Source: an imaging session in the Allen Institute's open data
# A motor cortex neuron earns water by recovering its resting activity

When a mouse is rewarded for the activity of one neuron, we expect that neuron to be pushed beyond what it normally does. The neuron in this session never settled above its resting level. It burst freely while the mouse rested, fell quiet when the task began, and came most of the way back about seven minutes later. That return was enough to win water on four trials in five. The bursts also came back between trials, where they only postponed the next reward.

The neighbouring cells held a second surprise. Four of them look, on average, like ordinary licking cells, but they differ sharply in what aspect of a licking bout they follow. One went from a more than fourfold rise in fluorescence to no response at all across about 1.4 mm of difference in where the spout stood.

## The circuit and the experiment

Excitatory neurons in layer 2/3 of motor cortex combine input from sensory cortex, the thalamus and one another, and pass the result to deeper output neurons. A brain–computer interface gives one of these cells a direct effect on the world. The animal is never told which cell counts. It has to find some action or internal state that includes that cell.

Other work with this task shows that mice improve within tens of trials, and that the chosen cell raises its activity more than most neighbours do. The rise is concentrated around reward, with little change just before the trial starts (Daie and colleagues, 2026, a bioRxiv preprint).

Here, 22 cells chosen by the experimenter were followed 125 µm deep in the primary motor cortex of a six-month-old male mouse. Excitatory neurons carried the slow calcium indicator GCaMP6s, whose brightening reports bursts of spikes. About three minutes of rest preceded 101 trials lasting 25 minutes in all. How much training the mouse had on earlier days is not recorded.

Each trial began with a sound and the withdrawal of a water spout. Whenever one cell, the conditioned neuron, brightened past a threshold, the spout advanced in steps of about 0.7 mm. Nine steps within ten seconds brought it to the mark where a lick released water. The next trial could start only after the neuron had been quiet for half a second.

This session had one unusual feature. The rig was set to deliver a pulse of blue light after each trial, and the detector was switched off meanwhile, typically for 2.4 seconds (range 1.2 to 5.3). The mouse had received two brain injections whose contents are not recorded. If they supplied a light-sensitive protein, the pulses may have acted directly on the circuit. About a quarter of the task recording was lost to these gaps and their aftermath.

Responses below are percentages above a cell's baseline fluorescence, with the background glow subtracted for the neighbours. All measurements come from this one session.

## The conditioned neuron recovers lost ground

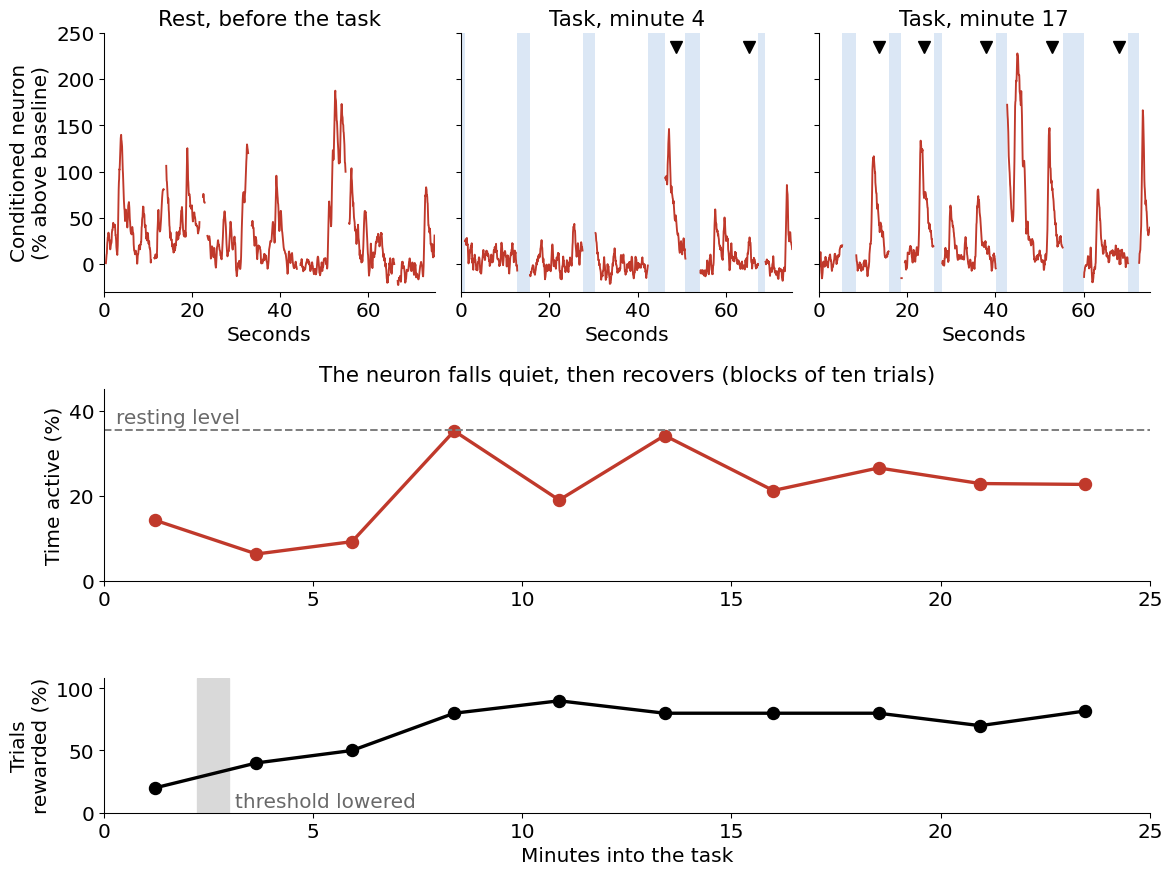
*Top: the conditioned neuron at rest, early in the task and later. Triangles mark water, and blue bands mark the gaps around the light pulses. Below: its activity and the mouse's success across the session.*

At rest the conditioned neuron was active, meaning more than 40% above baseline, for about 35% of the time, allowing for an image that was then 14% brighter. In the first 30 trials this fell to 10%. Over the remaining 71 trials it rose to 26%, with no further upward trend. Its typical burst was then the same size as at rest, a little over 90% above baseline. No other recorded cell gained as much mean activity, and quiet cells did not brighten along with it.

The mouse won 2 of its first 12 trials, 9 of the next 18, and 57 of the last 71. The first improvement was probably a gift. Between trials 10 and 13 the experimenter lowered the threshold from about 62% to about 27% above baseline, and the neuron was no more active in the trials that followed.

The second improvement belongs to the neuron. Judged throughout by the final, easier rule, its activity would have won 30% of the first 30 trials and 65% of the rest. These estimates run somewhat below real success. But by the same rule, its resting activity would have won about 68% of imaginary trials. The trained neuron did about as well as the idle one.

One explanation is that starting the task put the cortex into a state that did not favour this cell, and that the mouse then found its way back to one that did. This fits the view that fast interface learning reuses activity patterns the circuit already has (Golub and colleagues, 2018, in monkeys). The session cannot show that reward caused the return. Simple habituation to the task or the light could have done it too. Nor is the resting level a precise benchmark: in different half-minutes of rest the neuron was active between 16% and 59% of the time.

## Its bursts return even when they are costly

A well-targeted skill would produce bursts after the cue and silence between trials. This neuron showed little of that discipline. One to two seconds after the light, shortly before the earliest possible cue, its active time rose from 7% in the early trials to 31% in the later ones. Between 1.5 and 4 seconds after the cue, when bursts were useful, it rose from 15% to 28%. Over the whole stretch from the cue to the first lick or the time limit, it rose only from 11% to 19%.

Bursts between trials had a price, because the next trial waited for silence. They delayed it by more than a second after 2 of the first 30 trials, and after 24 of the next 70. The longest delay was 20 seconds. Such waiting took up about 14% of the later session.

The cue itself produced no immediate response in the neuron. In later trials the first burst began a median of 2.4 seconds after it, with the middle half spread from 1.6 to 4.3 seconds. Bursts were modestly more frequent a few seconds into the trial, about 13 per minute, than at its start, about 8 per minute. Some of that difference is expected from the enforced silence before the cue.

The change therefore looks like a general increase in readiness to burst. This may be common in the task. Daie and colleagues measured pre-trial activity after the enforced silence, when this neuron too showed no gain. They also found that the waits between trials lengthened, by about one second on average, against about two here.

Rebound from the light is a rival explanation for the bursts between trials. Against a simple rebound, similar pulses were seldom followed by bursts early on, and longer pulses were not followed by more activity. Because the light followed nearly every trial, its role cannot be excluded.

## The neuron stops bursting when the tongue starts

On rewarded trials the conditioned neuron's last burst began a median of 1.5 seconds before the tongue touched the spout. Its average signal peaked 0.6 seconds before contact. Much of this order is built into the task, since the burst brings the spout.

The silence that followed is not built in. During 57 two-second periods of drinking in the later trials, the neuron began just one burst, a rate of 0.5 per minute. At a comparable delay after bursts that led to no licking, it began about 9 per minute. The pause was therefore tied to licking or reward, and was not simply exhaustion after a burst.

Four other cells took over at this moment. They produced only 1 to 3 calcium events per minute at rest, against 5 to 11 during the task. Task events predicted 15% to 55% of their fluctuations in held-out trials. Local inhibitory neurons recruited during licking could explain the hand-over, as could withdrawal of the conditioned neuron's input. Neither was measured.

## Two cells follow how far away the spout is

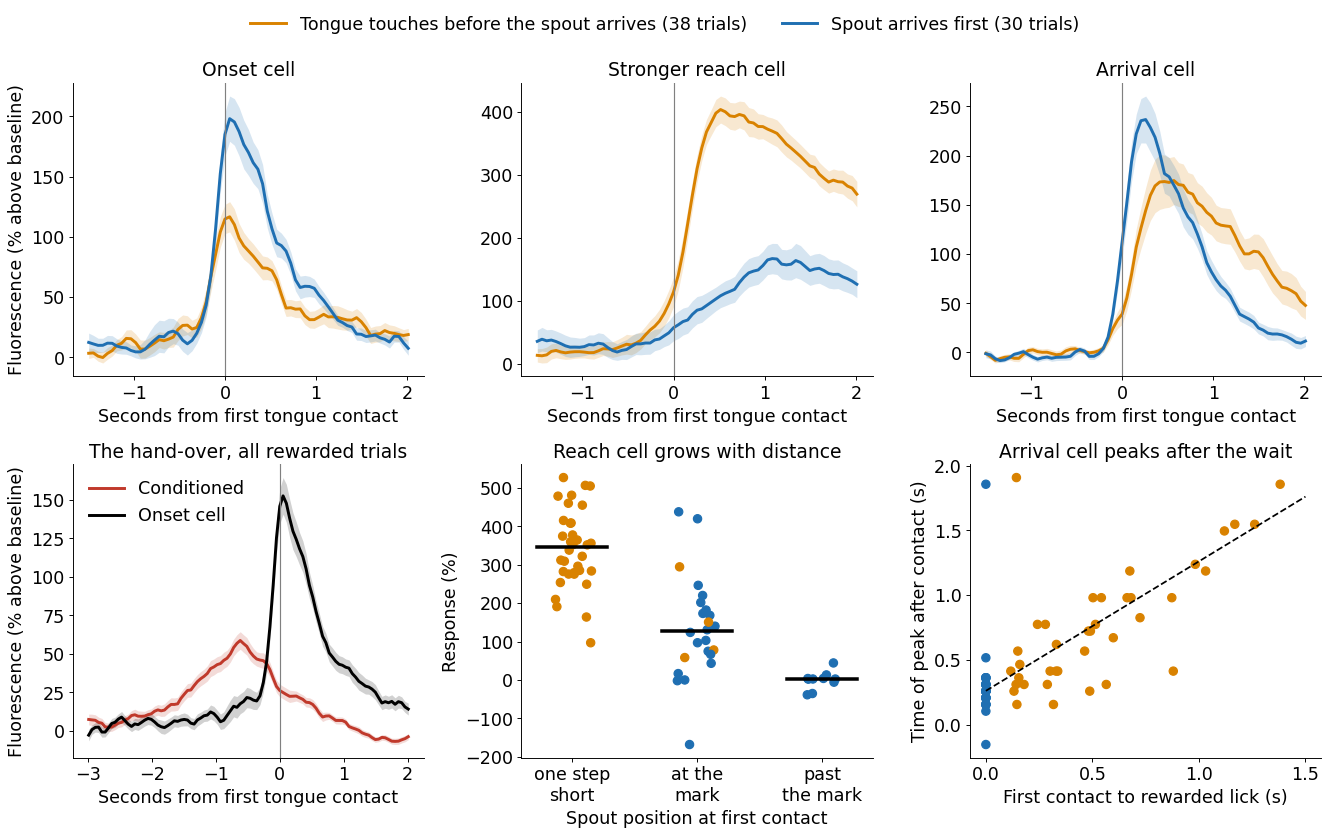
*Top: three cells around the first tongue contact, with standard errors. Bottom: the hand-over from the conditioned neuron, and single trials for two of the cells. The dashed line marks a peak 0.26 seconds after the rewarded lick.*

The mouse often did not wait for the spout to finish its journey. On 38 of the 68 rewarded trials the tongue touched it before it reached the mark, in four cases during the last step. On other trials it had already run a step beyond. The first contact thus happened to find the spout at one of three distances.

Two cells, called reach cells here, were very sensitive to this. In the first second of licking, the stronger one rose by a median of 345% when the spout was one step short (34 trials), although it typically closed that gap within half a second. The cell rose by 127% with the spout at the mark (24 trials), and by 2% with the spout past the mark and closest to the mouth (10 trials). The second reach cell followed the same order, at 96%, 39% and 11%. The mouse licked equally in all three cases, making 13 to 14 contacts in two seconds.

An early lick is also a dry lick, so these cells might be signalling missing water. That cannot be the whole explanation. Among trials on which the very first contact released water, the stronger cell still distinguished the two nearer positions, at 127% against 2%. Nor did it need water: it rose by about 270% and 360% in the two failed trials with a visible run of licks at a spout one step short.

Brain movement, measured only about once a second, is a serious rival. The tissue shifted by a micrometre or two during early licks, and such shifts could account statistically for up to half of this cell's variance. Yet the link between an earlier touch and a larger response remained strong when measured movement was allowed for (rank correlation about 0.8 before, above 0.7 after). It held in both halves of the session. Quiet cells brightened by only 11% to 13% on either kind of trial.

The best guess is that these cells take part in long or effortful tongue protrusions, or in the posture that goes with them. Neurons in tongue and jaw motor cortex are known to encode lick direction (Mayrhofer and colleagues, 2019), so sensitivity to distance is plausible. The tongue's path was not measured here, and spout position depended on the conditioned neuron's bursts and on how soon the mouse chose to lick, so "reach" is an interpretation.

## Two others mark the start of licking and the spout's arrival

A third cell, the onset cell, was the earliest of the four. It reached half its peak about 0.15 seconds before first contact, peaked at about 150% around contact, and usually faded while licking continued. On the longest waits for the spout it rose again when the spout arrived. Its preference was opposite to that of the reach cells. Its median response was 61% with the spout farthest away and 153% with it closest. Timing against behaviour is good to about a tenth of a second, so it may be active during the first protrusion rather than ahead of it.

The fourth, the arrival cell, peaked a median of 0.26 seconds after the rewarded lick. When the mouse had to lick for longer before the spout arrived, the peak moved with the wait, by 0.95 seconds for every second. On the 13 trials with the longest waits it came 1.2 seconds after first contact.

Reward-related responses are known in motor cortex (Lee and colleagues, 2022), but this is not a pure water signal. On long waits the cell had already risen by about 90% on average during the dry licks, and then climbed steeply around the rewarded contact. It also responded to three of four brief dry licking bouts at the nearby spout between trials. It may instead report, or help make, a lick at a spout within easy range.

Together, these four cells show how much an average "reward response" can hide. Within one second, the same patch of cortex distinguishes the start of licking, the distance to the target and the target's arrival.

## One cell follows the burst even when the spout stays still

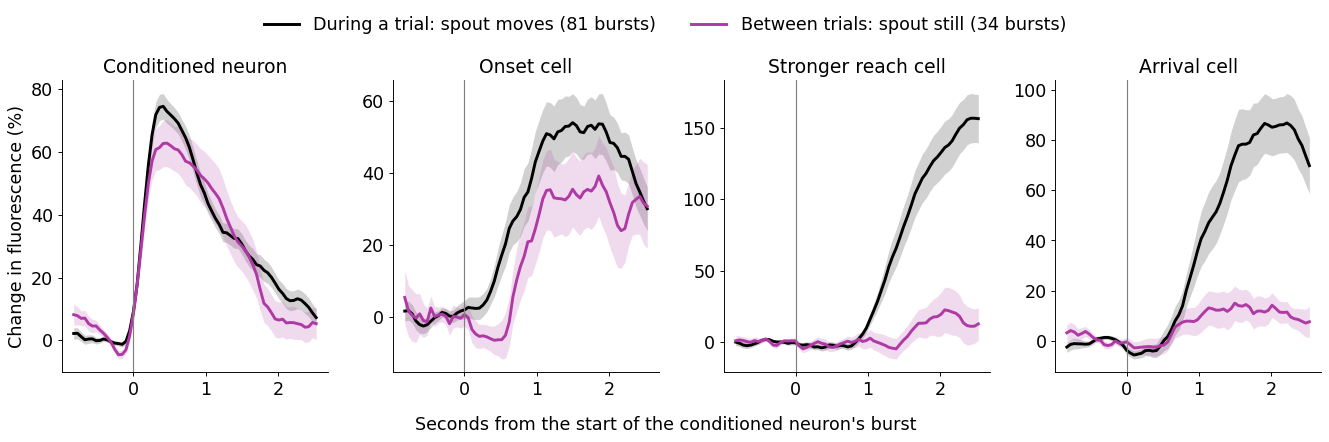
*Four cells after large bursts of the conditioned neuron, during trials (black) and between trials (purple), as changes from the level just before the burst. Shading shows standard errors.*

The wasted bursts between trials provide a natural control. They started from a raised level and peaked at least as high as the useful ones, but no spout movement was recorded. Licking followed within three seconds after 72% of 81 large bursts during trials, and after only 9% of 34 between trials.

Without the spout's movement, the reach and arrival cells lost most of their response. Averaged from half a second to two seconds after the burst began, the stronger reach cell rose by 6% instead of 66%, and the arrival cell by 13% instead of 63%. The conditioned neuron thus seems to recruit them mainly through the outside world: it moves the spout, and the mouse licks.

The onset cell was different. It rose by 34% after bursts between trials, against 47% during trials, and reached half its peak after about 0.8 seconds in both cases. The rise appeared in 14 of the 17 intervals that contained such bursts, and remained when no tongue contact occurred. The cell also tended to climb during these pauses anyway, by about 13% at other moments equally long after the light, so only about 20 of the 34 percentage points are clearly tied to the burst. After 32 comparable bursts at rest, before the task, the same cell rose by only 2%.

So in the task, a burst of the conditioned neuron tended to be followed by the cell that marks the start of licking, even without the spout's approach. The delay is far too long for a direct synapse. One guess is that the burst belongs to a rehearsed routine whose next step is preparing to lick. The onset cell might instead accompany a small mouth movement that never reaches the spout. The contrast with rest does not prove that the link was learned that day, because the context differed too.

## The neighbours change on their own schedules

Only one cell clearly rose together with the conditioned neuron's bursts, and none detectably led them. This partner was correlated with the conditioned neuron at rest (0.34) and in the task (0.27), where chance correlations stayed within about 0.2 and 0.1 respectively. Shared input is the simplest explanation.

The partner did not share the recovery, however. It was strongly active 35% of the time in the first nine trials, only 8% to 9% of the time in trials 10 to 60, and 26% thereafter. It came back about eight minutes after the conditioned neuron, and success did not improve when it did. This argues against a single change in arousal lifting both cells.

The weaker reach cell moved the other way. Away from licking, its mean signal fell from 39% in the first seven minutes to 5% in the last ten, while its baseline dimmed by only about a tenth. Its response to licks at a spout one step short shrank too, from about 290% to 55%, as the waits for the spout shortened. It could still flare by 500% late in the session, so it had not drifted out of view.

This cell tended to be low when the conditioned neuron was high (correlation −0.18). It was also the only cell with a sizeable response at trial start, 36%, which may reflect the sound or the retreating spout. As a guess, its decline reflects the fading of restless, unproductive attempts to reach the water.

Most cells had little to do with any measured event. For 15 of the 22, the cue, spout movements, licks and water together predicted no more than 4% of the signal in held-out trials. Eight of these nevertheless produced at least two calcium events per minute. They may follow the paws, whiskers or posture, none of which could be measured.

## What the session suggests

This small, hand-picked sample cannot give the proportions of cell types in motor cortex. It does show that rising activity in a conditioned neuron need not be new activity. Measured against the first trials, this cell more than doubled its active time. Measured against rest, it had at most recovered. What the task added was a context in which its familiar bursts brought the spout, were followed by a cell tied to the start of licking, and gave way to cells that may be concerned with reaching the water.

